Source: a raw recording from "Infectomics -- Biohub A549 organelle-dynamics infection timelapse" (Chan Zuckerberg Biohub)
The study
Live A549 human lung adenocarcinoma cells carrying fluorescent reporters were imaged over time on Mantis, a combined label-free and light-sheet microscope. With this marker pair the record lists dengue-infected cells (MOI 5, well B4, 9 fields) and uninfected controls (well C3, 9 fields).

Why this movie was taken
It is one control field from well C3, with no virus or vehicle added, for comparison with infected wells; it was not chosen for any event. Top panel: fluorescence, green = H2B (nucleus), magenta = CAAX (plasma membrane). Bottom panel: label-free phase of the same field, one plane. No channel reports infection. 0.201 µm per pixel; 44 frames, 27.9 min apart, from 4.5 h to 24.5 h after the other wells were infected (taking the archive's 'hours post perturbation' as the first frame). Fluorescence is a projection that may not span the whole cell depth, shown at fixed contrast with gamma 0.7; the brightest parts can saturate. Bleaching, drift and focus are not corrected, so brightness or sharpness changes may be technical. Fields of one well can overlap and are not independent replicates.

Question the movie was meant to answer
How do nuclei, plasma membrane and overall cell appearance behave over about 20 h in uninfected cells, as a baseline for infected wells?

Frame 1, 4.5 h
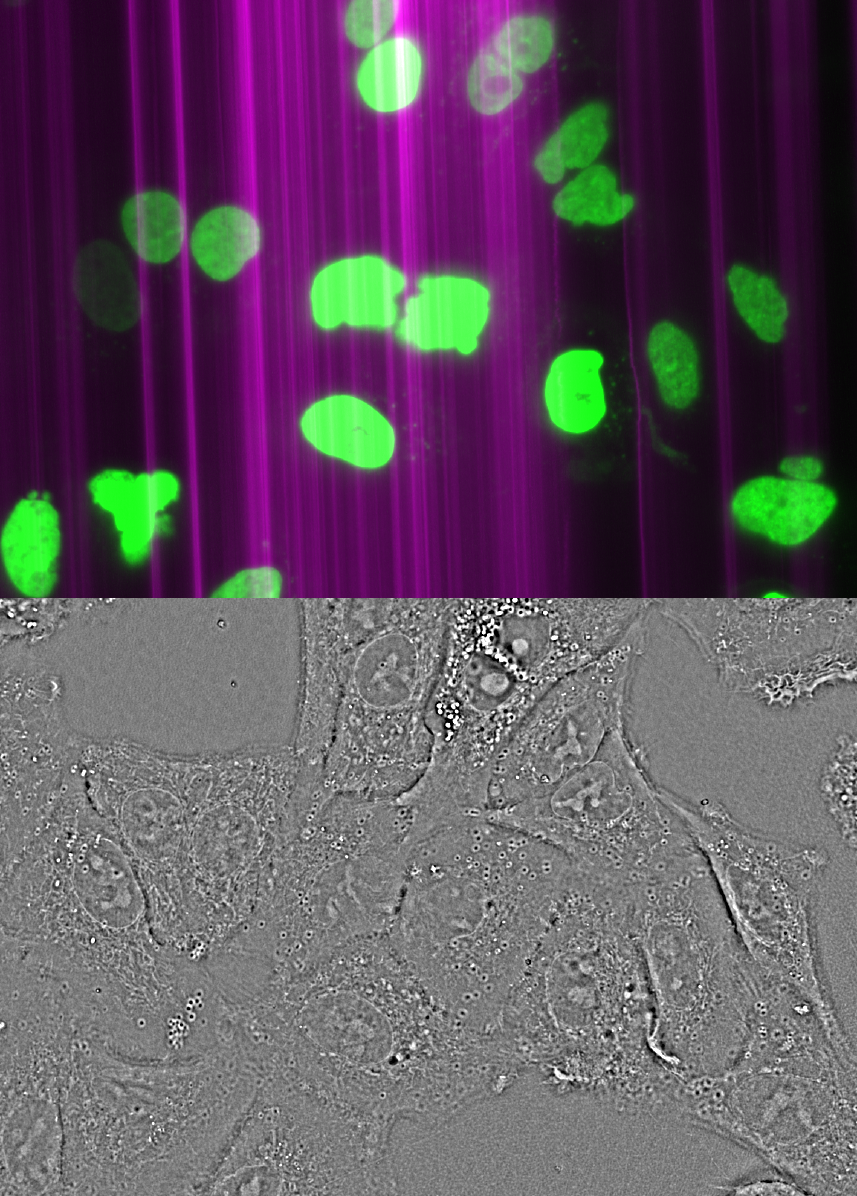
These are A549 cells, a lung adenocarcinoma line of alveolar epithelial origin, which spread, crawl and divide on the substrate as a loose sheet. H2B is built into nucleosomes, so its reporter follows chromatin through interphase, mitosis or death. CAAX is a lipid-anchoring motif that should outline the plasma membrane, but light-sheet striping swamps it here, so cell borders must be read from the phase image. With no virus added, this field asks how much division, movement and death occur anyway over 20 h, the baseline for judging dengue effects.

The cells are now mostly flat, attached and in interphase. They form a patchy sheet with thin lamellae bordering open substrate, and phase shows intact nuclear outlines, nucleoli and granular cytoplasm, probably mitochondria, vesicles and lipid droplets. No cell is rounded with condensed chromosomes. Two bright, lobed nuclei face each other at the centre and may be sisters from a recent division, though their mitosis was not filmed. H2B level differs widely between neighbours, most likely from uneven reporter expression. A triangular, lobed nucleus and a small chromatin body beside another nucleus, possibly a micronucleus, fit the chromosomal instability of cancer lines. One area near the top is packed with refractile granules around two nuclei, suggesting vacuolation or stress even without infection.

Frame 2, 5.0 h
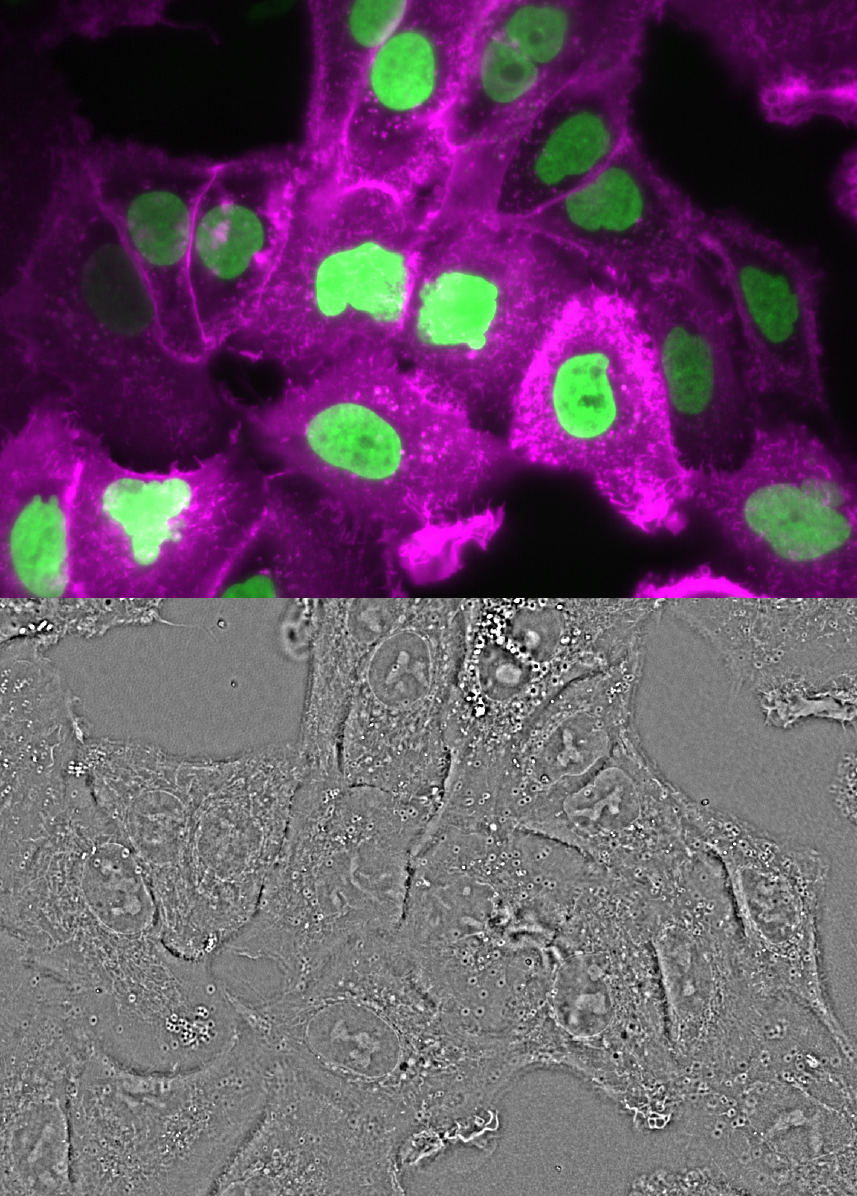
The cells at the sheet's free edge are actively probing open substrate. Between the two frames a folded, CAAX-rich ruffle appeared at the lower margin, with matching refractile folds in phase, and another edge further along became crumpled. Such ruffles are typically driven by Rac- and Arp2/3-dependent actin assembly, with the membrane lifting where it fails to adhere; actin itself is not labelled. The sheet has barely advanced, so this is exploration more than migration.

CAAX is now readable because the striping, an imaging artefact, is gone. It outlines cell contacts, fine surface protrusions and internal puncta, probably endosomes, plus a patch beside one left-hand nucleus that could be Golgi or recycling endosomes. One cell carries much more CAAX, most likely higher expression.

A membrane boundary now separates the two bright central nuclei, placing them in different cells; this is compatible with sisters after cytokinesis but does not prove it. No cell entered mitosis or died.

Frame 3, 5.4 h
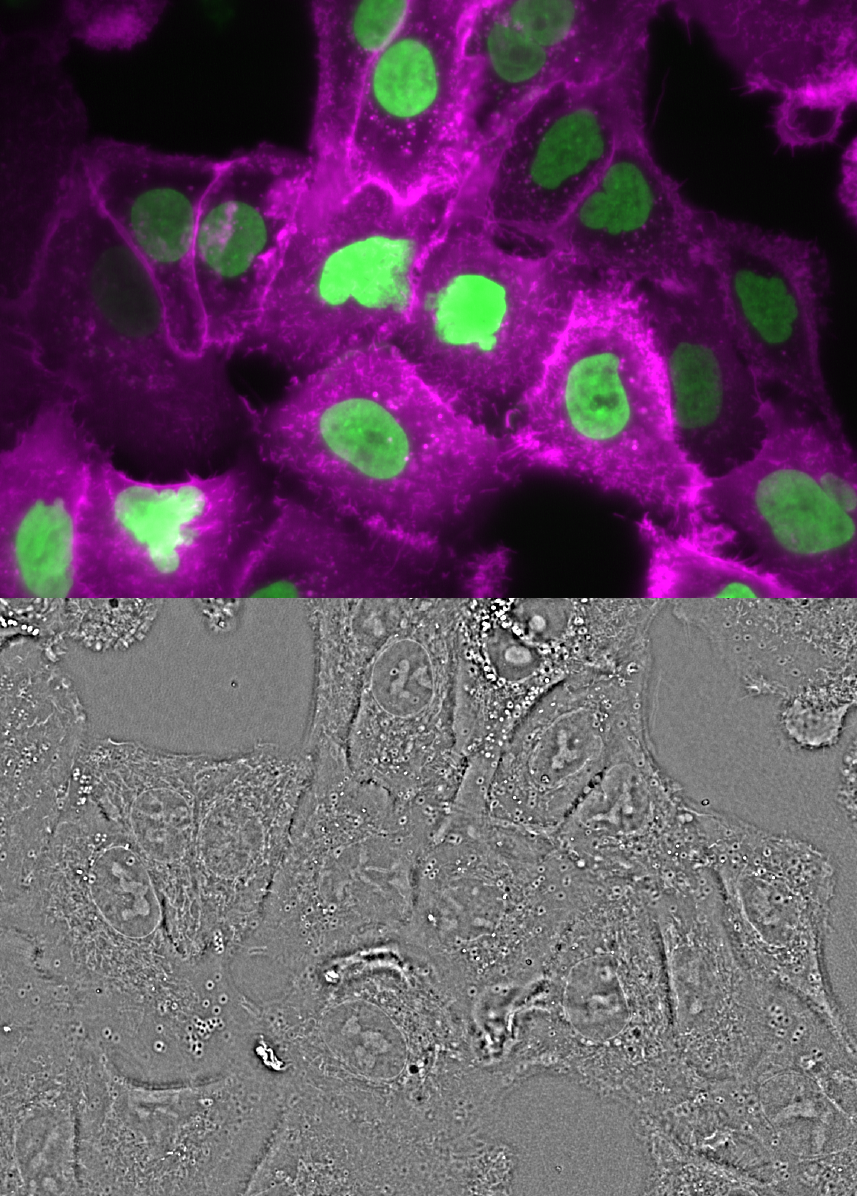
The cells bordering the lower gap have moved from probing to spreading into it. The tall ruffle at that margin has gone, and flat, granular cytoplasm now fills its place. The lower-right neighbour has also pushed in, with its nucleus at the edge of view, so the part of the gap in the field shrank by nearly a fifth, from about 690 to 570 µm². Exploration is therefore now accompanied by real advance. Lamellae probably hold ground when new adhesions stabilise the actin network, while unattached ruffles fold back; neither process is labelled.

The two cells above the gap carry refractile ridges in phase, one already there at 5.0 h and one new. Neither has a clear CAAX match, and the new one coincides with a faint arc in the H2B channel, so adherent debris is at least as likely as a membrane fold. At the upper-right edge, a flat fold has curled into a CAAX-rimmed loop, perhaps a circular ruffle or macropinocytic cup, though one time point cannot show uptake.

Chromatin stays in interphase form, with nuclear lobes and buds persisting, and no cell in view divides or dies.

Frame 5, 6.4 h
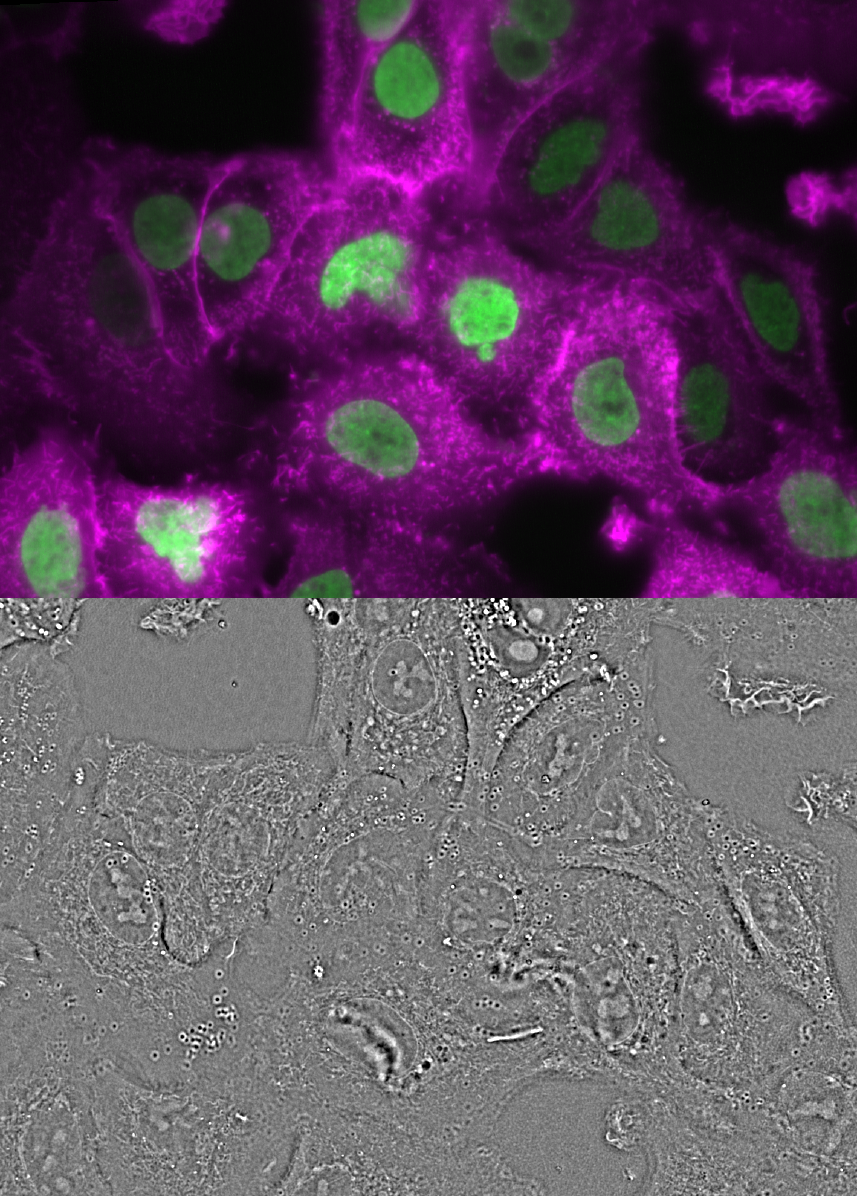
The cells keep remodelling their free edges, but the lower gap has stopped closing, so the earlier advance looks intermittent. The lower neighbour's nucleus still travels steadily toward the gap, roughly 6 µm in about an hour relative to surrounding nuclei, so that cell is moving its body while the margin stalls. Actomyosin forces and adhesion turnover probably drive this, though neither is labelled.

At the upper-right edge, the curled loop did not persist; two crumpled, CAAX-rich folds now stand there, and another has appeared in the gap. Phase shows matching refractile ridges. They are most likely ruffles on lamellae too thin and dim to see, although shed membrane cannot be excluded. The loop's short life favours transient ruffling and gives no evidence of uptake.

The bright central nucleus now reveals nucleolar voids and a necked chromatin bud that persists, consistent with a nuclear bud in an interphase cell. H2B dimming across several cells is probably technical. No visible cell divides or dies.

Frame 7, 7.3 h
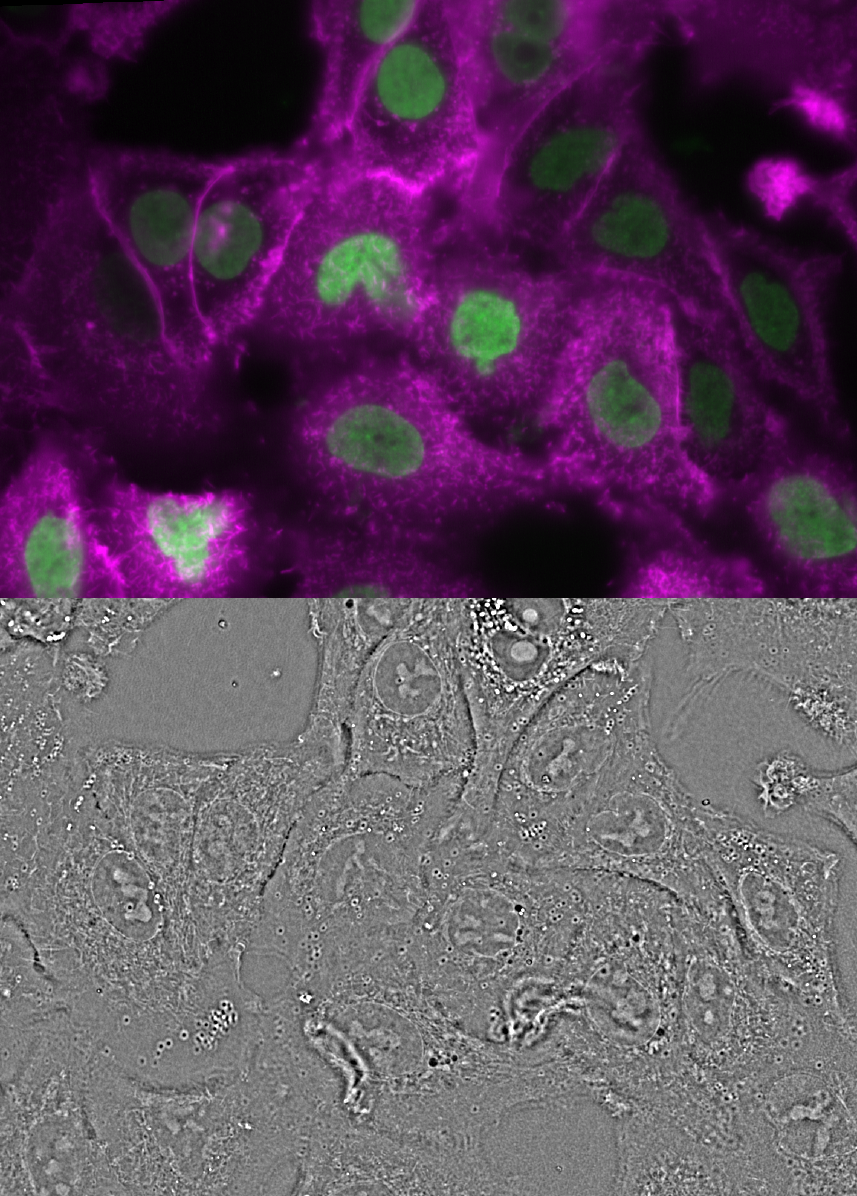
The cells around the lower gap have resumed closing it, which strengthens the view of stop-start advance. The isolated CAAX-rich fold flattened, then disappeared, while granular cytoplasm moved inward from the upper and right margins, by roughly 5 µm in phase. Reintegration of the fold into a spreading lamella is likely, though its membrane cannot be tracked.

At the upper-right edge, the elongated fold lengthened and then shifted out toward the field edge, while its neighbour rounded into a crumpled cap. Phase now shows that cap at the tip of a thin, continuous sheet, favouring a ruffling lamella over shed membrane.

The refractile ridges over the cells above the gap still lack a clear CAAX match, and one has shifted off a nucleus. A mobile body without plasma-membrane signal fits adherent debris better than a dorsal fold, though neither is proven.

The left of the two bright central nuclei has become more deeply indented, probably through cytoskeletal pressure or rotation. Its neighbour keeps its bud. No visible cell divides or dies.

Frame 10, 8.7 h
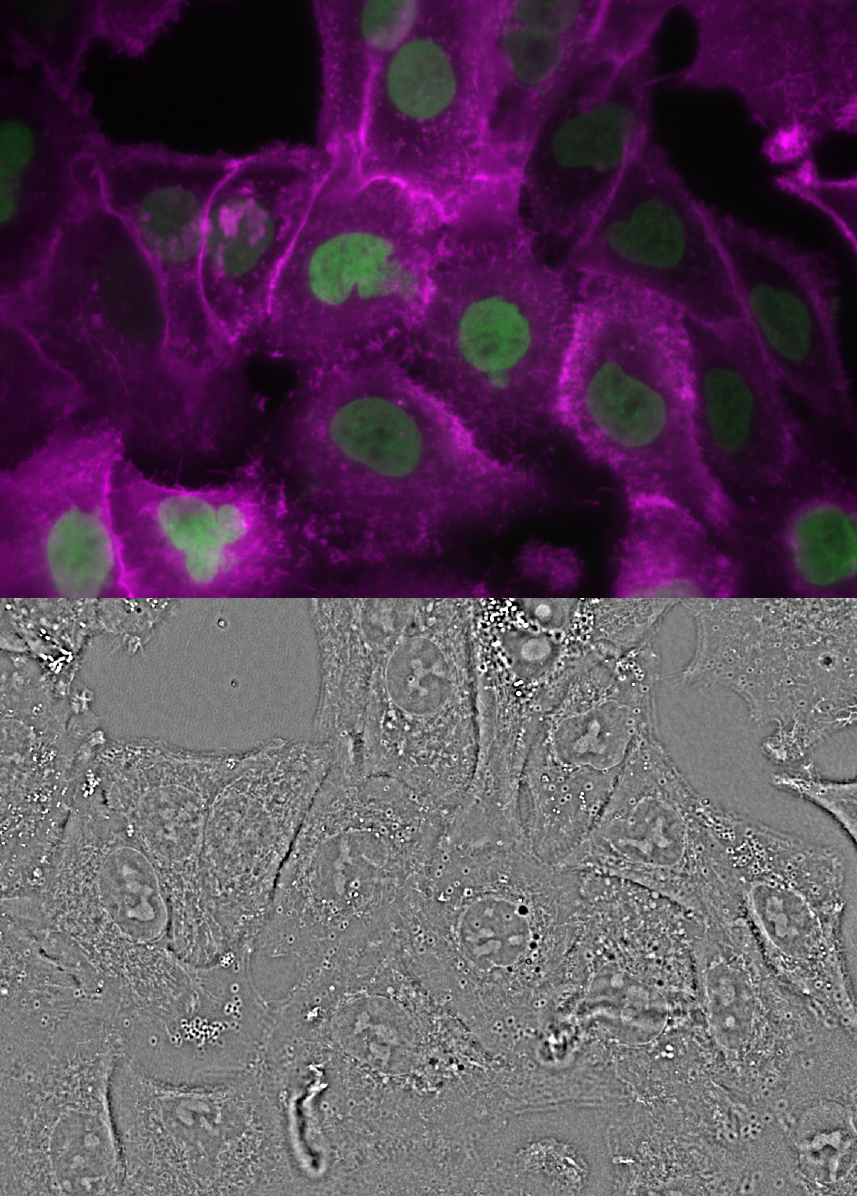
The cells at the free edges keep reversing between protrusion and retraction. At the upper right, the crumpled, CAAX-rich cap did not settle into a lamella: it broadened into a ruffled margin, shifted, then collapsed to a small remnant beside a tapered cell process. Meanwhile the cell above it filled its thin lamella with granular cytoplasm, and a neighbour carried its nucleus in from the left. Below, the gap held at roughly 430–480 µm² until 8.2 h, and a new granular patch with matching CAAX now stands in it, probably a fresh ruffle.

In the right cell of the left-hand pair, the CAAX patch over the nucleus grew and from 8.2 h separated into a few clusters, compatible with a Golgi or endosomal compartment, or dorsal folds.

The left central nucleus's wide notch has narrowed to a cleft, so that deformation is partly reversible. One phase ridge moved about 10 µm while the nucleus beside it barely did, again without CAAX, favouring loosely attached material. No visible cell divides or dies.

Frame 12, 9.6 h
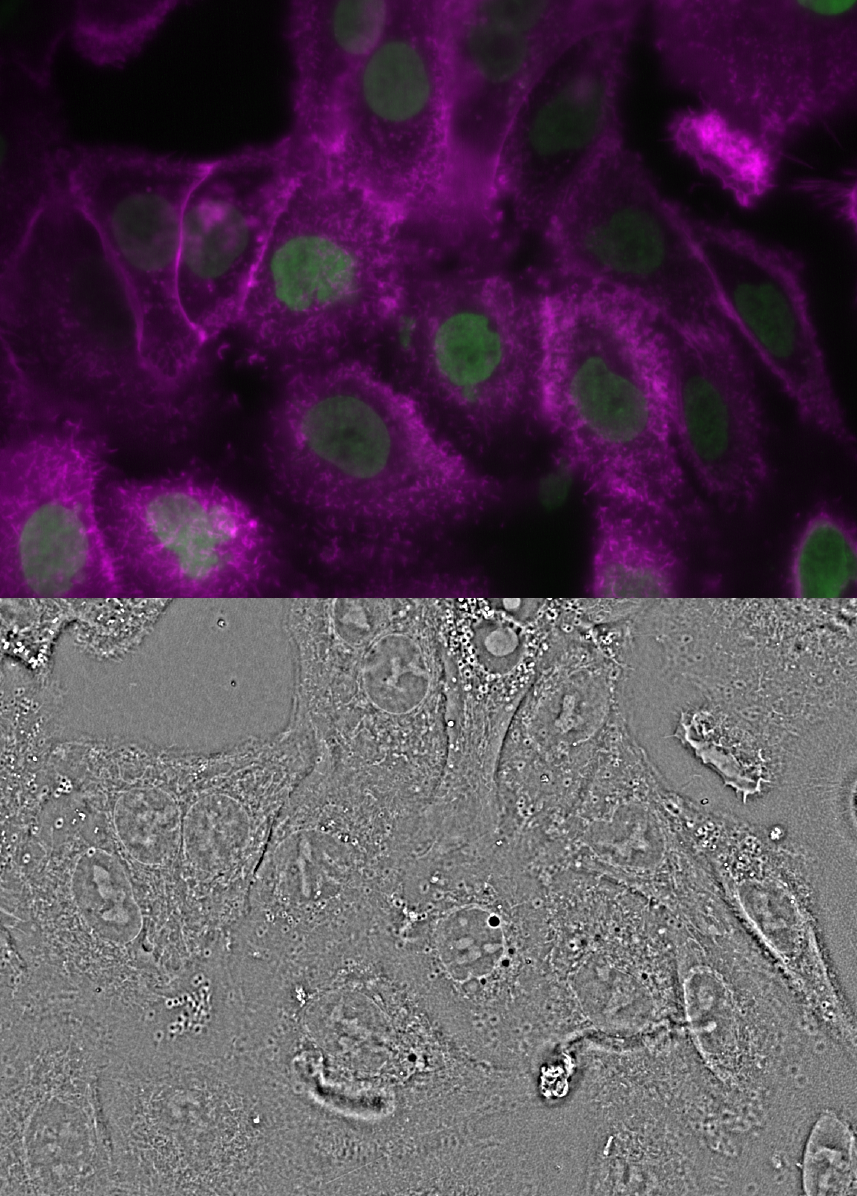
The cells at the upper-right edge again turned a free margin over quickly. The tapered process was still extended at 9.2 h, but by 9.6 h it had largely withdrawn from view, and a crumpled, CAAX-rich body with spiky protrusions stood in the gap. Retraction and refolding of membrane, with Rac/Arp2/3-type ruffling, probably explains it, though phase shows no clear connection to a cell, so a shed fragment remains possible. The lower gap's ruffle folded at 9.2 h and then vanished.

The right central nucleus gained a small notch exactly where a dark, droplet-like inclusion abuts it in phase. That inclusion has sat at the nuclear edge since about 6.8 h and has grown from 1.3 to 1.8 µm, so it, perhaps a lipid droplet or vacuole, probably dents the envelope. Its partner's cleft continued to close.

The refractile clump on the migrating ridge carries faint H2B-channel signal, as the ridges did at times from the start, and so does another clump beside the right central nucleus. This favours debris from dead cells, or autofluorescence; the left ridge also swung round without CAAX. No visible cell divides or dies.

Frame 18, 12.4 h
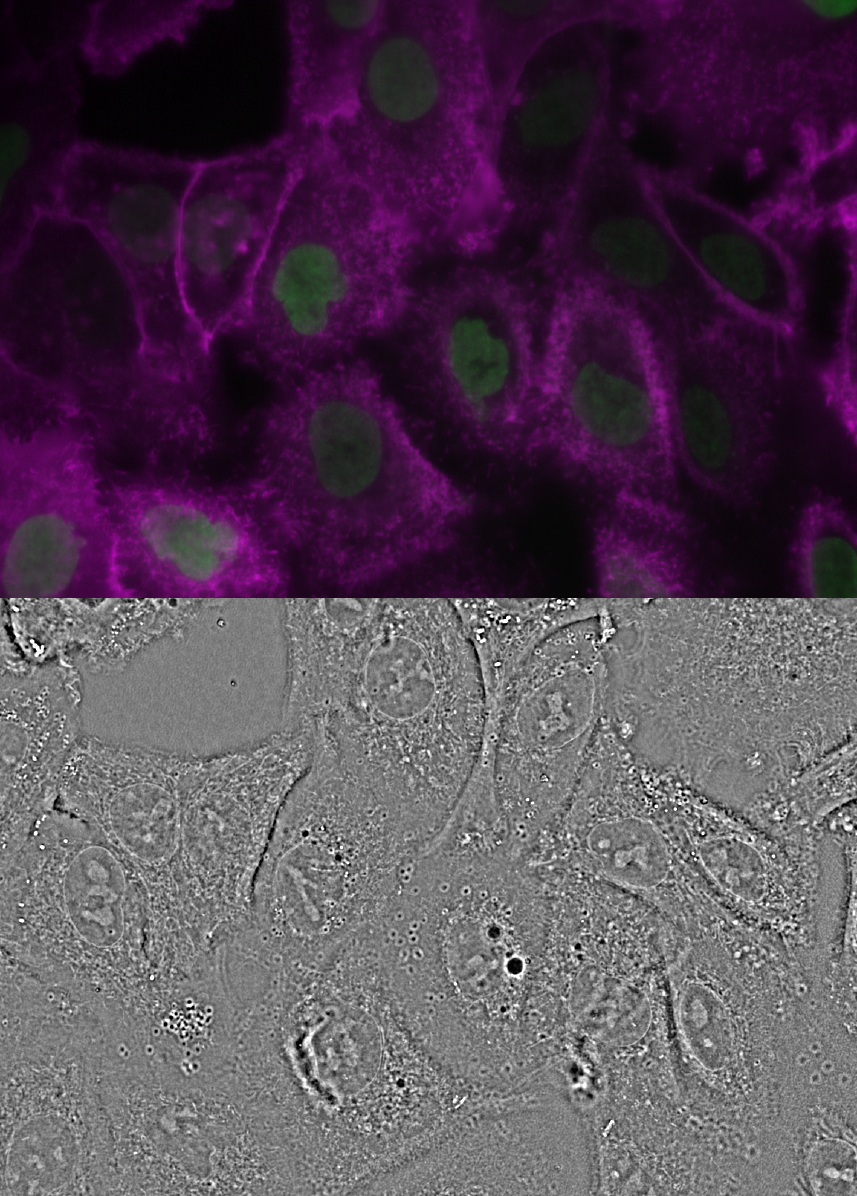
The cells around the upper-right gap have nearly sealed it: the open substrate there fell from about 550 µm² to 50 µm² as a broad, flat lamella spread from above with its margin still ruffling, and a further cell entered from the right. The lower gap, by contrast, held at about 280–370 µm², neither closing nor reopening, although the cytoplasm above it drew into a taut strand, probably under contraction.

The spindle cell at the right shifted its nucleus up along its axis and lost its long tail, shortening sharply after 11.9 h and leaving fine CAAX strands resembling retraction fibres. The granule-packed cell at the top moved out of view by about 11.5 h, so it was still motile despite looking stressed.

In the right central cell, two inclusions enlarged, to about 2.3 and 2.9 µm, as the H2B notch deepened and the nucleus narrowed, strengthening the indentation reading. They are dark where nucleoli are bright, which now favours fluid-filled vacuoles over lipid droplets, though focus matters; swelling or fusion could enlarge them.

The left-hand pair's CAAX patch dispersed to puncta, and H2B-channel signal at the refractile clumps faded. No visible cell divides or dies.

